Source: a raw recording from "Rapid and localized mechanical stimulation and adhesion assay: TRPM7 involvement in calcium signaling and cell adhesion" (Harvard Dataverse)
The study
The authors vibrate the soft gel beside single human umbilical vein endothelial cells (HUVECs) with a glass probe and record intracellular calcium. One series varies the gel coating; the other compares siRNA against the ion channel TRPM7 with non-targeting siRNA.

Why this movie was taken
It is one of many recordings, collected to compare conditions across cells, and was not chosen for what it shows. This cell received non-targeting control siRNA 2 days earlier and sits on a fibronectin-coated 20 kPa polyacrylamide gel at 37 C. Left: DIC. Right: same field, YPet/ECFP ratio of the Cameleon calcium sensor (higher = more calcium), log colour scale: blue 1.5 or less, cyan 2.0, green 2.7, yellow 3.7, red 5 or more. Brightness follows sensor fluorescence; colour in dim areas is unreliable. 40x widefield; pixel size about 0.4 µm (inferred). There are 22 unevenly spaced frames over 563 s: frames 1-6 every 30 s (0-150 s), frames 7-13 about 4-10 s apart (259-293 s), then every 30 s. The stimulus (about 207 Hz, probe about 6 µm from the cell edge, then lifted) fell between frames 6 and 7 and was not filmed; probe position was not logged. Fluorescence is smoothed and background-subtracted, with no bleach or drift correction.

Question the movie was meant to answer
Does the calcium ratio in this control cell differ before and after the vibration, and if so where and for how long?

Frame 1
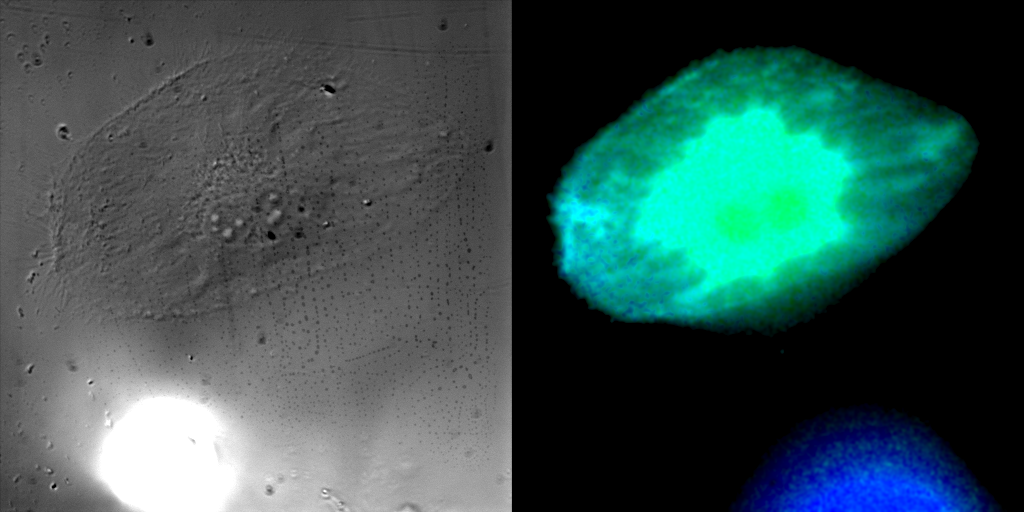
The subject is a single endothelial cell gripping fibronectin through integrins, which connect the gel to its contractile actin. In endothelial cells generally, pumps hold cytosolic calcium near 100 nM, far below the levels outside and in the ER. Calcium can rise through plasma-membrane channels, including stretch-sensitive ones and TRPM7, or by IP3-driven ER release. The vibration will strain the gel and test whether that pull, carried through adhesions and cytoskeleton, raises calcium. Non-targeting siRNA should leave TRPM7 intact, making this cell a reference for the knockdown.

The cell is well spread and polarised, with fine retraction-like fibres along one blunt end, linear textures suggesting stress fibres toward the tapered end, and organelles crowded around the centre. Two rounded areas containing nucleolus-like bodies suggest that it is binucleate.

The Cameleon ratio is low and fairly even, about 2.2 through the thick centre, with no wave or hot spot, consistent with rest. It is slightly higher over the two probable nuclei, which may reflect how the sensor behaves there rather than more calcium. The lower values at the fibre-bearing edge are uncertain because thin cytoplasm gives little signal.

The bright rounded body in DIC, facing the long margin nearer the blunt end, is at least 50 µm across and about 30 µm away. It is probably the glass probe, since the same group's earlier rig used a tip about 50 µm wide (PMC3203865). The low-ratio glow lies elsewhere and is not part of this cell. One frame cannot show whether the baseline is steady.

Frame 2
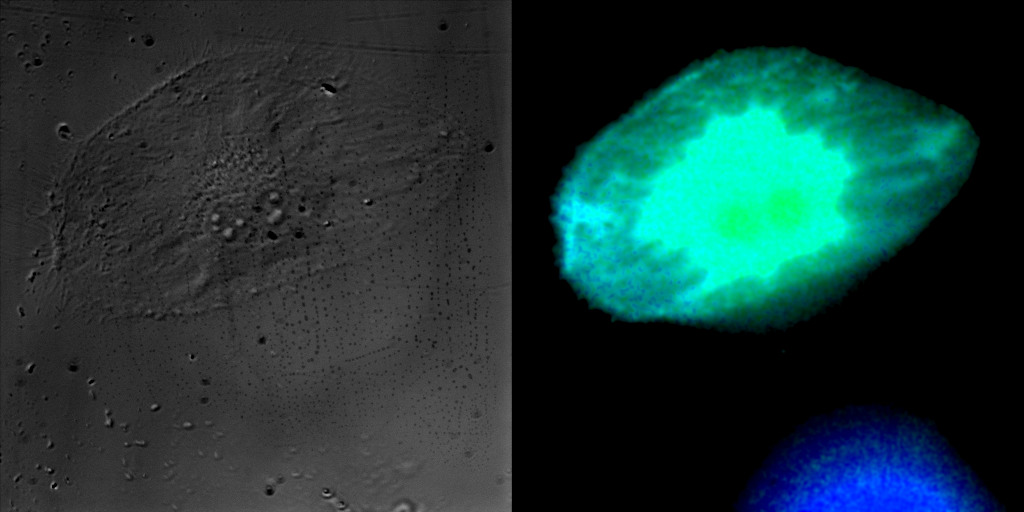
The cell is holding its resting calcium level: over the first 30 s the Cameleon ratio stays near 2.2 through the thick centre, and no wave, spark-like spot or edge rise appears. Calcium leaking in is presumably being matched by pumps that return it to the ER and outside, although two frames 30 s apart could miss a brief transient between them. The slightly higher ratio over the two probable nuclei persists, which fits a standing property of the sensor there better than a passing calcium release.

The adhesions also seem to hold, since the outline, nucleoli and central organelles stay in place. The fibres at the blunt end look crisper, but the transmitted light changed at the same time, so this is not clear evidence of retraction.

The bright body beside the cell has gone, so the probable probe has been raised clear and the cell rests without it. The low-ratio glow is unchanged elsewhere, so it is probably something else, such as an out-of-focus cell or fluorescent debris.

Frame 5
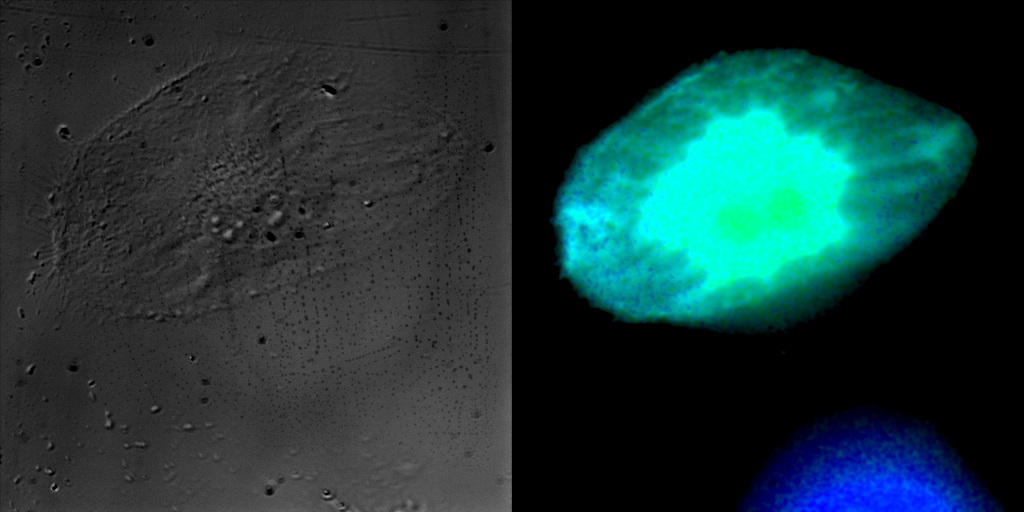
The cell stays at rest, and its baseline now covers 120 s: the Cameleon ratio in the thick centre is about 2.1, with no wave, edge rise or local hot spot. That argues against slow, sustained oscillations, which some endothelial cells show spontaneously, although transients lasting a few seconds could still fall between samples. Leak and pumping therefore appear balanced, probably with little IP3-driven release.

Since the first frame the ratio has slipped by about 2-3% everywhere, in the centre, both ends and the upper margin alike. Calcium could be falling a little across the whole cell, but so even a decline fits uncorrected YPet bleaching at least as well, and such drift would work against seeing a later rise.

The central organelles, tapered end and long margins stay in place. The blunt end, however, has begun to pull in slightly, by roughly half a micrometre, which suggests that contractile tension there slightly exceeds what its adhesions hold, as at the rear of a polarised cell.

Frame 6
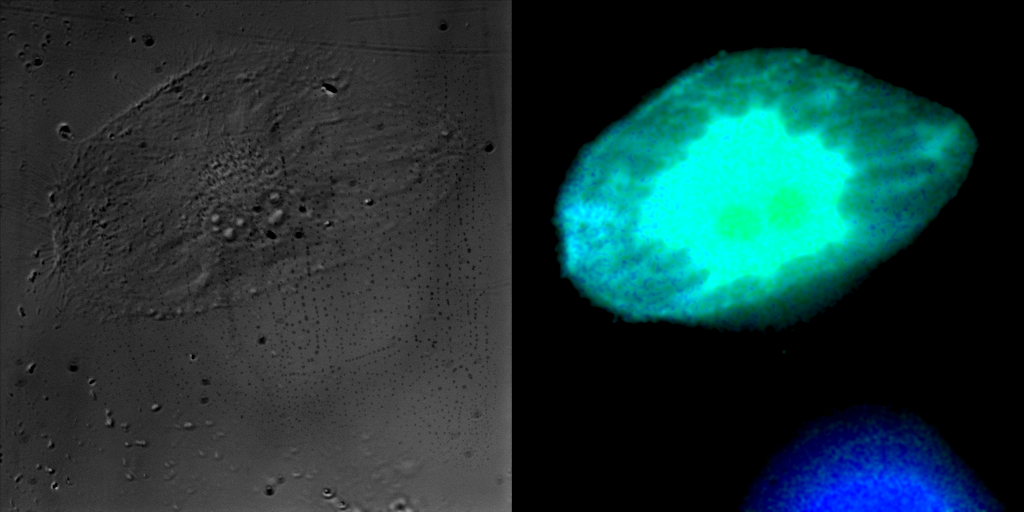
The cell ends its baseline at rest, with no calcium wave, edge rise or local hot spot. This is frame 6, the last before the vibration, taken at about 150 s.

The Cameleon ratio has slipped to about 2.1 across the thick centre, roughly 3% below the start. Pumps could be lowering calcium a little, but a small, gradual, widespread decline without a wavefront fits YPet bleaching or background drift at least as well. The two nuclear areas have fallen by the same fraction, so they keep the same contrast with the cytoplasm, as expected if one slow drift affects the sensor everywhere.

The blunt end has now crept inward by about 1 µm since 30 s, while the long margin beside it and the central organelles hold their places. This slow shortening at one end, with no calcium rise visible there, is probably ordinary rear retraction. Any response to vibration should therefore be judged against quiet, slightly falling calcium, a long margin at rest and a blunt end already on the move.

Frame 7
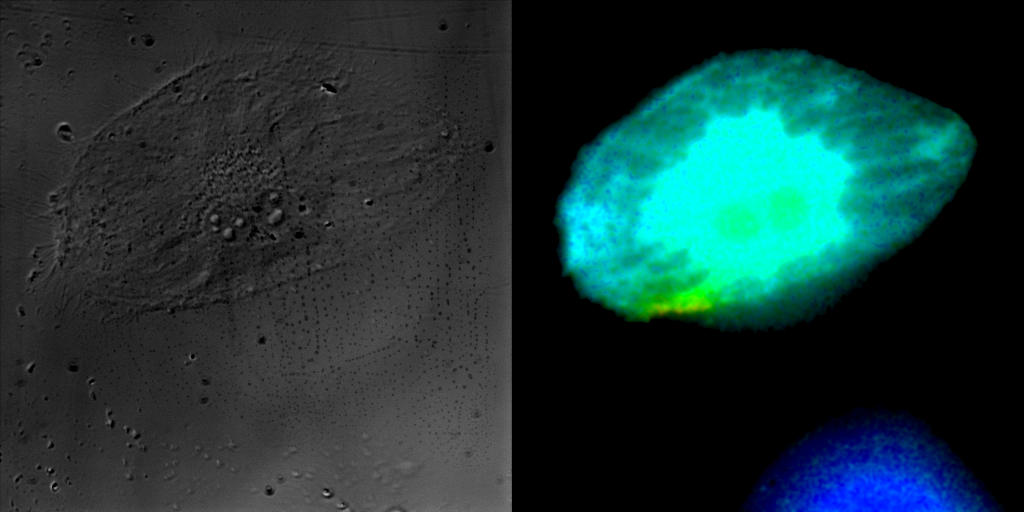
The cell now has a local calcium rise at one margin. This is frame 7, taken at about 259 s and the first after the unfilmed vibration. Along the long edge nearer the blunt end, a strip roughly 30 µm long reaches a Cameleon ratio averaging about 3, with points near 3.5, and a weaker rise grades about 20 µm inward. The centre, both nuclear areas and the tapered end stay near baseline. Bleaching or drift would not produce such a local increase.

Calcium entry through strained plasma-membrane channels, possibly including TRPM7, would fit this site, with buffers and pumps limiting its spread; local IP3-driven release is also possible. Debris on the gel facing this strip, within about 50 µm of the edge, was rearranged during the gap and nowhere else so clearly, so the probe probably touched down on this side, where strain would be greatest. In the same group's earlier experiments most cells responded globally, but about a fifth responded only near the probe (PMC3203865). The 109 s gap hides the onset and any earlier, wider rise.

The same margin, still throughout the baseline, has drawn in by about 1 µm and looks more ridged. Calcium-driven contraction or strain-loosened adhesions could explain this, and some refocusing adds to the sharper texture.

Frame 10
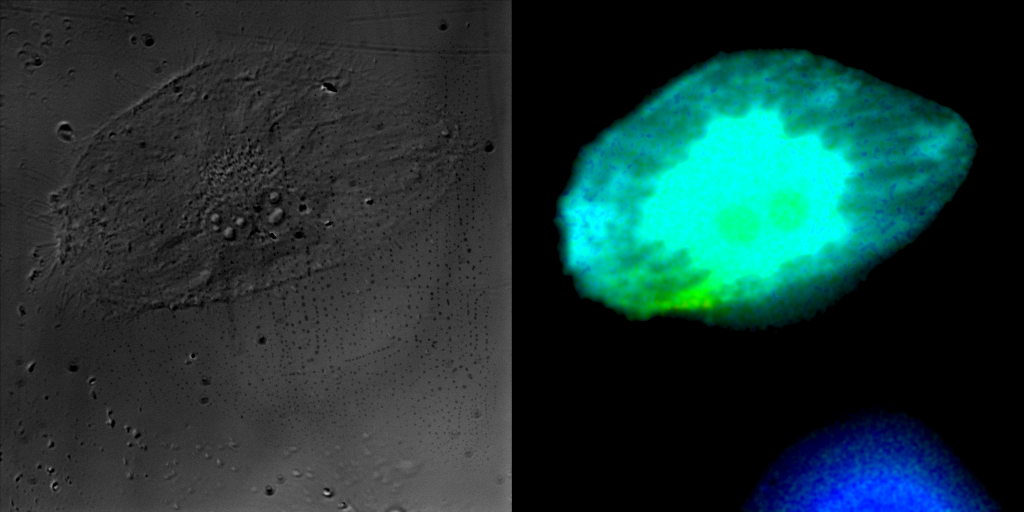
The cell keeps feeding calcium into the same margin for several seconds and then starts to bring it down. These frames fall at about 263, 268 and 273 s. The strip's Cameleon ratio holds near 3.0 on average through 268 s while the raised zone widens along the edge and inward, and the summed excess in the cell grows by more than half over the first post-vibration frame. By 273 s the strip has fallen to about 2.7. The first frames therefore caught the end of the rise rather than only its remnant.

Free calcium, even when buffered, should spread several micrometres within seconds, so a strip that stays high while its surroundings fill suggests that entry or release continued until about 268 s. The fall then suggests a weakening source, with diffusion and plasma-membrane and ER pumps catching up. Calcium about 20 µm from the strip peaks at 268 s and the rise shrinks steadily with distance, so it spreads like diffusion and not like a regenerative wave. The centre and nuclear areas stay near baseline. TRPM7 could contribute, but this movie cannot identify the channel.

The margin barely moves over these 10 s, so edge displacement does not explain the changing ratio.

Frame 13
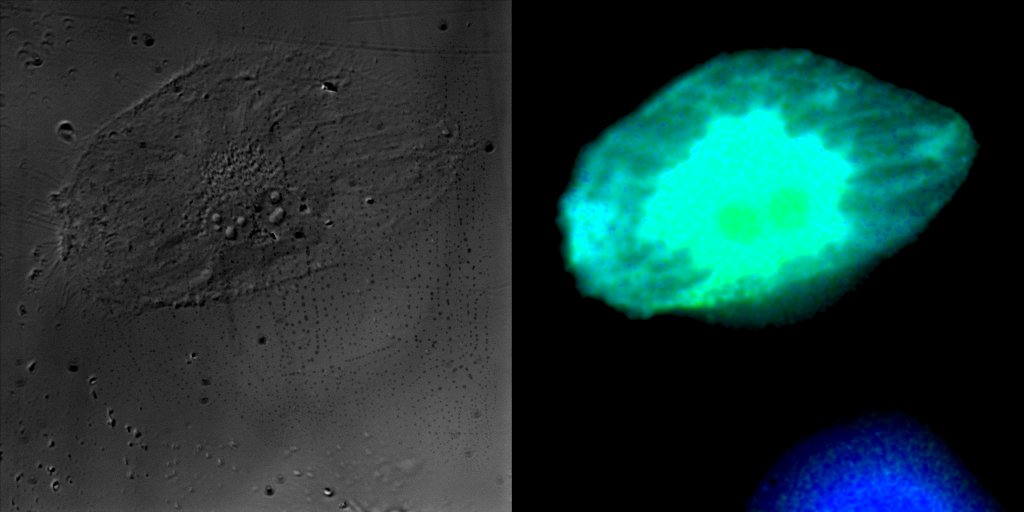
The cell is clearing its local calcium rise. These frames fall at about 278, 283 and 293 s. The strip's Cameleon ratio drops from about 2.5 to 2.3, so roughly half of the rise is gone by 278 s and three quarters by 293 s, leaving mainly a thin rim near 2.5. That pattern fits a closed or weakening source at or near the plasma membrane, with diffusion into the cell and pumps removing the excess. It does not identify TRPM7, and local ER release is still possible.

As the strip fades, cytoplasm 30-50 µm away and both nuclear areas reach a ratio about 2-3% above their level at 259 s, and the blunt end rises by a similar amount. The lag and the decline with distance fit diluted calcium spreading through the cell and into the nuclei; bleaching would push the other way, though background drift could account for part of so small a change. No wave forms.

The ridged margin keeps creeping inward, by about 1 µm since the first post-vibration frame, and the corner joining it to the blunt end does the same. This is too little to account for the strip's fading, which also shows in cytoplasm behind the edge.

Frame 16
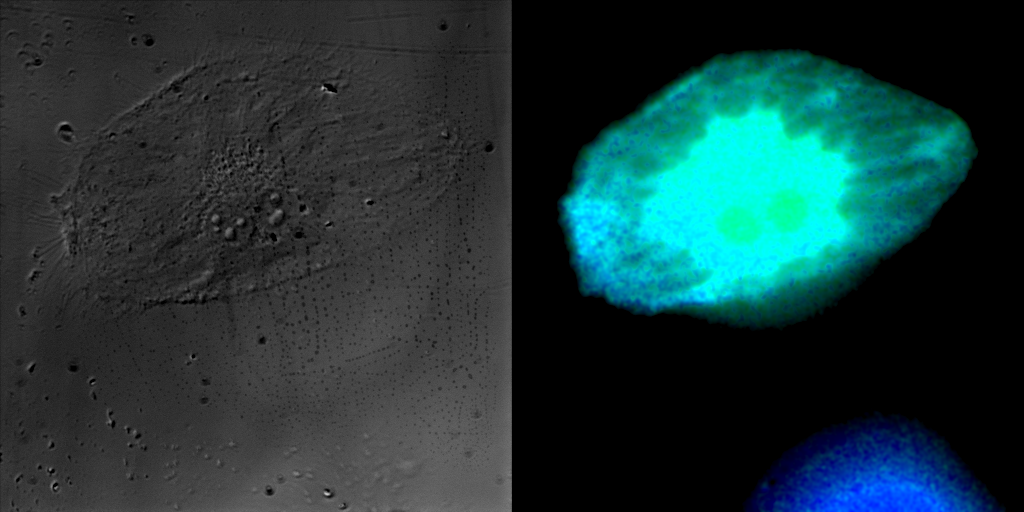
The cell has cleared its local calcium rise. These frames fall at about 323, 353 and 383 s. The Cameleon ratio along the margin is already about 2.05 in the first of them, with only a few per cent of the peak excess left, and slightly below 2 by the last. The visible rise therefore ended within about 34-64 s of the first post-vibration frame, which suggests that its source closed and plasma-membrane and ER pumps removed the excess. The nuclear areas lose their small elevation too.

By 383 s the margin and the cytoplasm for about 30 µm behind it read roughly 3% below their pre-vibration level, while the far side of the cell does not. Bleaching should not be so local, and the dip includes thick, bright cytoplasm. Pumps that stay activated after a calcium load could cause such an undershoot, although uneven background error remains possible.

No second rise appears, but the cell's grip is changing. The corner between the blunt end and the active margin pulls in by nearly 3 µm over these 90 s, faster than at any earlier time, and the margin by over 1 µm, while gel marks and the rest of the outline move little. Adhesions there are probably letting go under actomyosin tension.

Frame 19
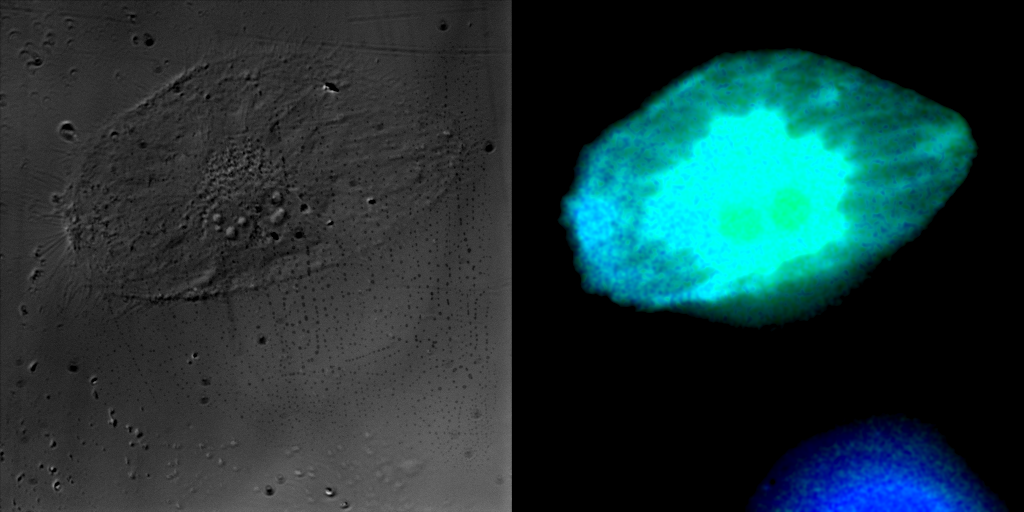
The cell is back at rest, with no second calcium rise at about 413, 443 or 473 s. The centre and nuclear areas barely change, and no wave forms, so no oscillations follow that this sampling can detect.

The formerly active margin stays between about 2.0 and 2.1, marginally higher at about 443 s than on either side. Bleaching does not reverse, so pumps relaxing toward their set point could contribute to that small recovery from the earlier dip, but it does not last, and drift or refocusing as the image shifts is at least as likely. Either way, the change is far smaller than the earlier rise to about 3. The blunt end stays low, near 1.95, and the tapered end is steady.

The blunt-end corner and the margin go on drawing inward, more slowly, by about 0.7 µm each. Fine fibres still link the receding edge to the gel and now look longer, as retraction fibres do when the cell body withdraws from adhesions that remain attached. The retraction thus continues with calcium at rest, so it does not need the rise to persist.

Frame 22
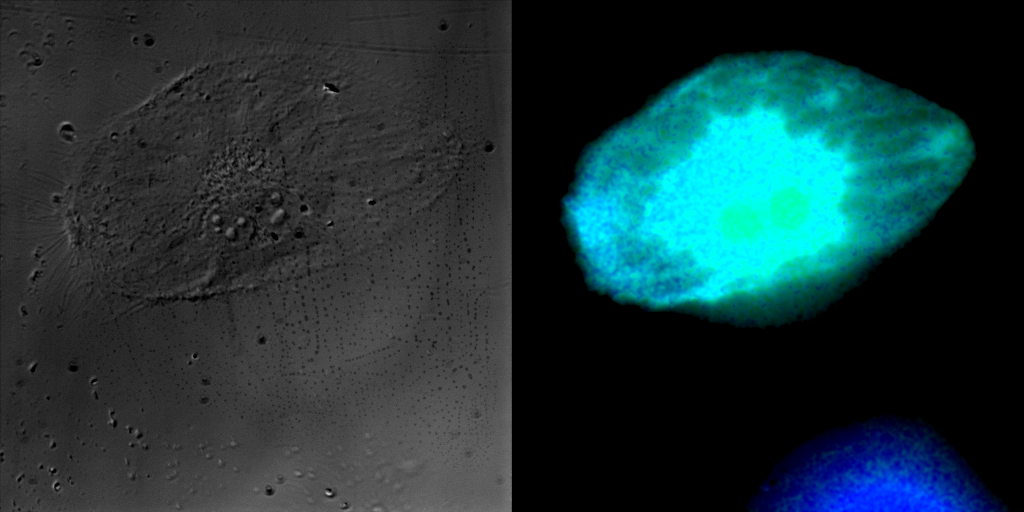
The cell ends the recording at rest, with no second calcium rise at about 503, 533 or 563 s. The Cameleon ratio across the thick centre slips slightly, to about 2.0, as it did before vibration. The far and near sides fall together, so a gradual, widespread decline fits bleaching or drift at least as well as falling calcium. The blunt end stays low, near 1.9, without recovering.

The active margin has almost stopped moving, but the corner at the blunt end pulls in by a further 1.4 µm or so, trailing fibres that stay attached to the gel. Some adhesions hold there while the cell body withdraws.

For this cell, then, the ratio did differ after vibration: along one margin it averaged about 3, with points near 3.5, faded over tens of seconds while a trace spread inward, and was back near baseline by about 323 s without repeating over the next 240 s. Its onset is hidden in the unfilmed gap. A local source that closed and was cleared by diffusion and pumps is the likeliest reading, and its place opposite the disturbed gel favours the probe as the trigger. One cell without a sham stimulus or TRPM7 knockdown still cannot prove that cause or identify the channel.

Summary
An endothelial cell keeps cytosolic calcium low by balancing leak and release against pumps, while integrin adhesions resist its actomyosin tension. During baseline (0-150 s) this cell's central Cameleon ratio was near 2.2, falling evenly to about 2.1. At 259 s, the first frame after vibration, a strip roughly 30 µm long at one margin near the blunt end was raised. It averaged about 3.0, with points near 3.5, through 268 s while the raised zone widened, then fell to about 2.3 by 293 s and near baseline by 323 s. A rise of 2-3% reached the central cytoplasm and nuclei late. There was no regenerative wave and no second rise through 563 s. A source that stayed open until about 268 s and then closed, with diffusion and pumps removing the calcium, is the likeliest reading.

The cell also retracted. The blunt end crept in by about 1 µm before vibration. The active margin was still until then, moved about 1 µm during the gap and about 4 µm by the end; the corner at the blunt end moved about 7 µm. Fibres lengthened behind the receding blunt end, so not all adhesions held.

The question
Partly answered. The ratio differs after vibration, clearly at one margin only: frames 1-6 (0-150 s) lack the strip, frames 7-9 (259-268 s) show it high and spreading, frames 10-13 (273-293 s) show it fading, and by frame 14 (323 s) it is near baseline. The visible rise therefore lasted at least 34 s and ended within about 64 s of frame 7. The unfilmed gap hides its onset and any earlier spread. Debris on the gel facing the strip was rearranged in that gap, so the probe probably worked on this side. Local responses near the probe made up about a fifth of responses in earlier work, which linked global ones to IP3-driven ER release (PMC3203865). Among three other control cells examined, two rose throughout the cell and one did not respond. One cell, without a sham stimulus or TRPM7 knockdown, cannot establish cause or channel.

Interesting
1. The active margin began to retract only across the stimulus gap, whereas the blunt end was already moving. Rear retraction in a polarised cell could explain the blunt end; contraction after calcium entry, or adhesions loosened by strain, could explain the margin. I am fairly sure of the movement but unsure of its cause. Sham-stimulated cells with labelled paxillin, with and without blebbistatin, would test it.

2. Calcium rose strongly on the margin facing the disturbed gel but hardly at the fibre-bearing end, and retraction at their shared corner was fastest after the calcium had largely cleared. Sustained calcium is therefore not needed for the later retraction, though a brief rise could start it. Confidence is low. Traction microscopy with fast calcium imaging could show which comes first; calcium-free medium or ER depletion could separate entry from release.

3. Both probable nuclei kept a higher ratio throughout and rose only 2-3%, about 20-35 s after frame 7. The standing offset probably reflects the sensor's nuclear environment, and the small late rise fits diluted calcium arriving, since nuclear calcium generally mirrors the cytosol (PMC8467696). Confidence is high for the offset, moderate for the late rise. In-cell calibration with ionophore and a nucleus-targeted sensor would test this; DNA staining would confirm two nuclei.

